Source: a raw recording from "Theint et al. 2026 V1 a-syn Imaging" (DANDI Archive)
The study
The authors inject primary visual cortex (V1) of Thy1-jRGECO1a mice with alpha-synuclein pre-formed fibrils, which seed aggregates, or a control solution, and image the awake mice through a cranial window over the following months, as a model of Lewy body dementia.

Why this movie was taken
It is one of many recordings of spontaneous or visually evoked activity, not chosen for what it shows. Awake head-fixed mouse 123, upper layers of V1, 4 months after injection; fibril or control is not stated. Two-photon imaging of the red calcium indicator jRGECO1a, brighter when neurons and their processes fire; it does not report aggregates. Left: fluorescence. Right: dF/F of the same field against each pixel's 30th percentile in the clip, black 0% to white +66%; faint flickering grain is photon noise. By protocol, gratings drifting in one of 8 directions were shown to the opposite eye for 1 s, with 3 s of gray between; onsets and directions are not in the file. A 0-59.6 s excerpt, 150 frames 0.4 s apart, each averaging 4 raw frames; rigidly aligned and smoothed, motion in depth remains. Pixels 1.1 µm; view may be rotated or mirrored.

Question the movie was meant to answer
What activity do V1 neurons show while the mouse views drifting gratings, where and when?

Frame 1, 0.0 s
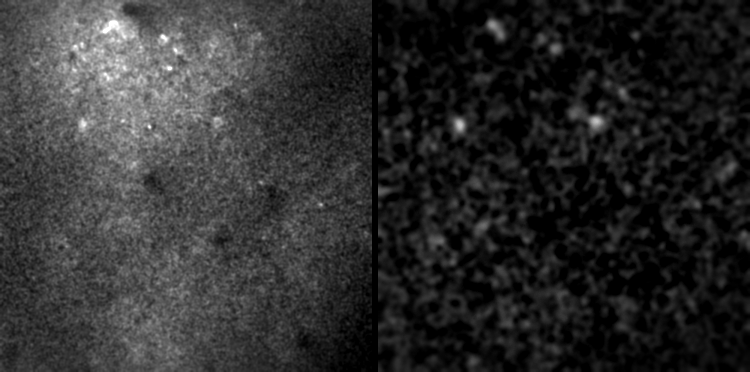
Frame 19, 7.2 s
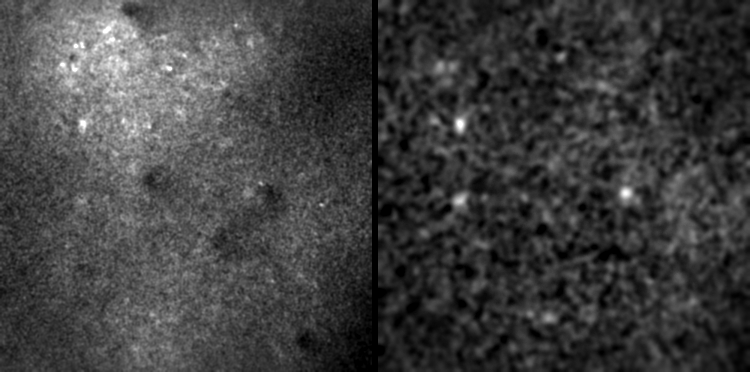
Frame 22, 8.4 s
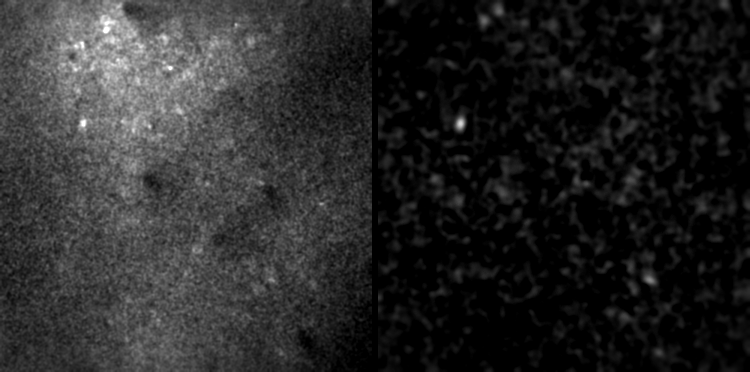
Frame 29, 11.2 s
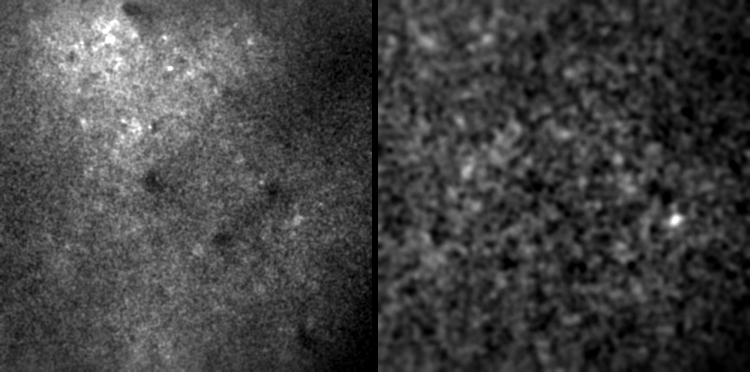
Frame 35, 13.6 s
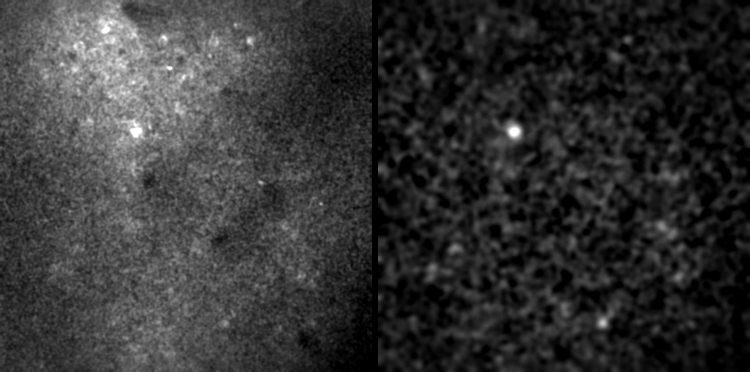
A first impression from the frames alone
One neuron answers in sets of two gratings every 16 s, with weak responses to the gratings between. Seen: strong onsets at 3.6/7.2, 20.0/23.6, 35.6/39.6 and 52.0/55.6 s. From 3.6 to 55.6 s is 52 s, or 13 cycles of 4 s. The cell is also active at 0.0 s, and a weak spot sits at its site near 12, 16 and 32 s, close to the cycle times between the main sets. Known: with 8 directions in fixed order, opposite directions fall 16 s apart and share an orientation. Inference: this is probably a visually driven, orientation-selective and broadly tuned cell with little direction preference, and its weak responses are the flanks of the tuning curve rather than noise. Neither grating order nor onsets are in the file.

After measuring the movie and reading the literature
One neuron tuned to grating orientation
One mouse visual-cortex neuron brightens on a 4-second beat, in all 8 of 8 slots of two neighbouring steps of a 16-second cycle but clearly in only 3 of 6 slots of the other two steps, as an ordinary orientation-tuned cell would if the gratings ran in a fixed order.

Neurons in mouse V1 commonly respond to one orientation of a moving grating and less, or not at all, to others. The question was whether one bright cell's pairs of flashes every 16 s, with faint flashes between, are that kind of tuning. The decisive test, a stimulus log, is not available, so labels remain inferred.

The pattern is in the pixels. The cell responds in 8 of 8 slots of two adjacent steps of a 16 s cycle. In the other two steps it responds clearly in 3 of 6 slots, marginally in 1 and not detectably in 2, judged against 600 cell-free sites in the same windows. The first reader was right that the weak spots at 12, 16 and 32 s are not noise, but they are unreliable. The 16 s cycle explains 82-84% of the variation between slots (p=0.0006). Display clipping compresses the strong responses; on pixels never clipped the cycle still explains 67-75% (p=0.003-0.011). Field-wide changes in brightness are divided out by the surround.

Was the grating order fixed? With the target cell removed, population activity in this movie repeats best at 32 s, eight gratings, and next best at 16 s. A 4 s beat is present in all 5 grating movies and not in the 1 spontaneous movie. The 32 s repeat is significant in this movie and 2 of the 4 other grating movies, suggestive in one, and absent in the 7-month session of this mouse. Random order is therefore disfavoured for this recording, but a fixed order is not shown for every session. Similarity at 4 s is not raised here, so a stepwise 45-degree order, which the flank reading needs, is untested.

If the order is stepwise, the orientation index is 0.35-0.48, near the published superficial layer 2/3 mean of 0.36, so the cell is not unusually broad. "Little direction preference" is not established: presumed opposite pairs do not differ significantly (nested p=0.21-0.43), but there are at most two repeats per direction and the brightest values are clipped. Fading of the weak responses is not significant (p=0.40-0.47).

No other grating movie shows this field, so the cell itself could not be retested. Tuned single-cell responses to eight grating directions in Thy1-jRGECO1a mice are already published, leaving nothing new about tuning. The source paper could not be opened. The mouse's treatment is not stated, so nothing follows about synuclein. The observation stands; its explanation, about 88% likely, is ordinary visual tuning in one cell.

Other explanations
1. Spontaneous or intrinsic rhythm, about 2%. Against: 4 s beat in 5 of 5 grating movies and not in 1 spontaneous movie.
2. Field-wide brightening, motion in depth or neuropil making the weak spots, about 5%. For: field-wide rises near 11.6 and 16 s, dips near 16.8, 40.4 and 57 s. Against: 3 of 6 weak slots exceed 600 control sites after surround division, with spots centred on the cell.
3. Onset responses varying with arousal rather than tuning, about 5%. Against: 16 s class structure. Arousal could still explain the two missing weak responses; no running or pupil data.
4. Fixed shuffled order in which slots 16 s apart share orientation, about 25% as to order. It keeps orientation tuning but removes the claim that weak slots flank the preferred orientation.
5. Direction preference: open. Presumed opposite pairs are 70/50 and 66/79% (clipped core) or 27/18 and 28/35% (unclipped pixels); nested p=0.21-0.43 over all measures in a check, at most two repeats per direction, so neither shown nor excluded.
6. Adaptation or predictability reducing weak responses: undecided, rho -0.37 to -0.43, p=0.40-0.47, 6 values.

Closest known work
PMC6181368 (opened), nearest: Thy1-jRGECO1a mice, layer 2/3 of V1, gratings in 8 directions, single cells with tuned responses. Same: indicator line, area, stimulus and kind of response. Differs: anesthetized, known labels, no synuclein injection. Nothing about tuning is left as new.

PMC7092962 (opened): orientation index averaging 0.36 in superficial layer 2/3 and weak superficial direction selectivity. This cell gives 0.35-0.48 if the order is stepwise. Differs: population study with known labels and different response measures.

PMC9981605 (opened): in predictable rotating gratings V1 responses to unexpected orientations are enhanced. Relevant only to possible effects of a fixed order.

PMC8643497 (abstract only): cortical dysfunction after striatal fibril seeding; related model, not this result.

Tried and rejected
Results that went against the reading:
- Pooled onsets show no 4 s lock in the main movie (p=0.91; R=0.019) or rec_16235716 (p=0.90 and 0.83); the population-similarity measure does.
- The slot-correlation test at 4 s lag is also positive in the spontaneous movie (0.116, p=0.005), so at that lag it reflects slow shared activity and is not used as evidence.
- 16 s single-site counts were 4, 3, 1 and 0 of 60 in the other grating movies and 2 of 60 in the spontaneous one.
- No 32 s repeat in rec_16235778; not significant in rec_16236173.
- Strong responses are clipped by display scaling, so my first amplitude and selectivity numbers were compressed; checked on unclipped pixels.
- Direction model and fading trend not significant.
A check returned nothing and was rerun as a check.

Could processing make it? Averaging 4 raw frames puts 4 s at exactly 10 frames, but the spontaneous movie, processed the same way, lacks the beat. No frames are repeated. Excerpting leaves under two 32 s cycles, which limits direction and fading tests.

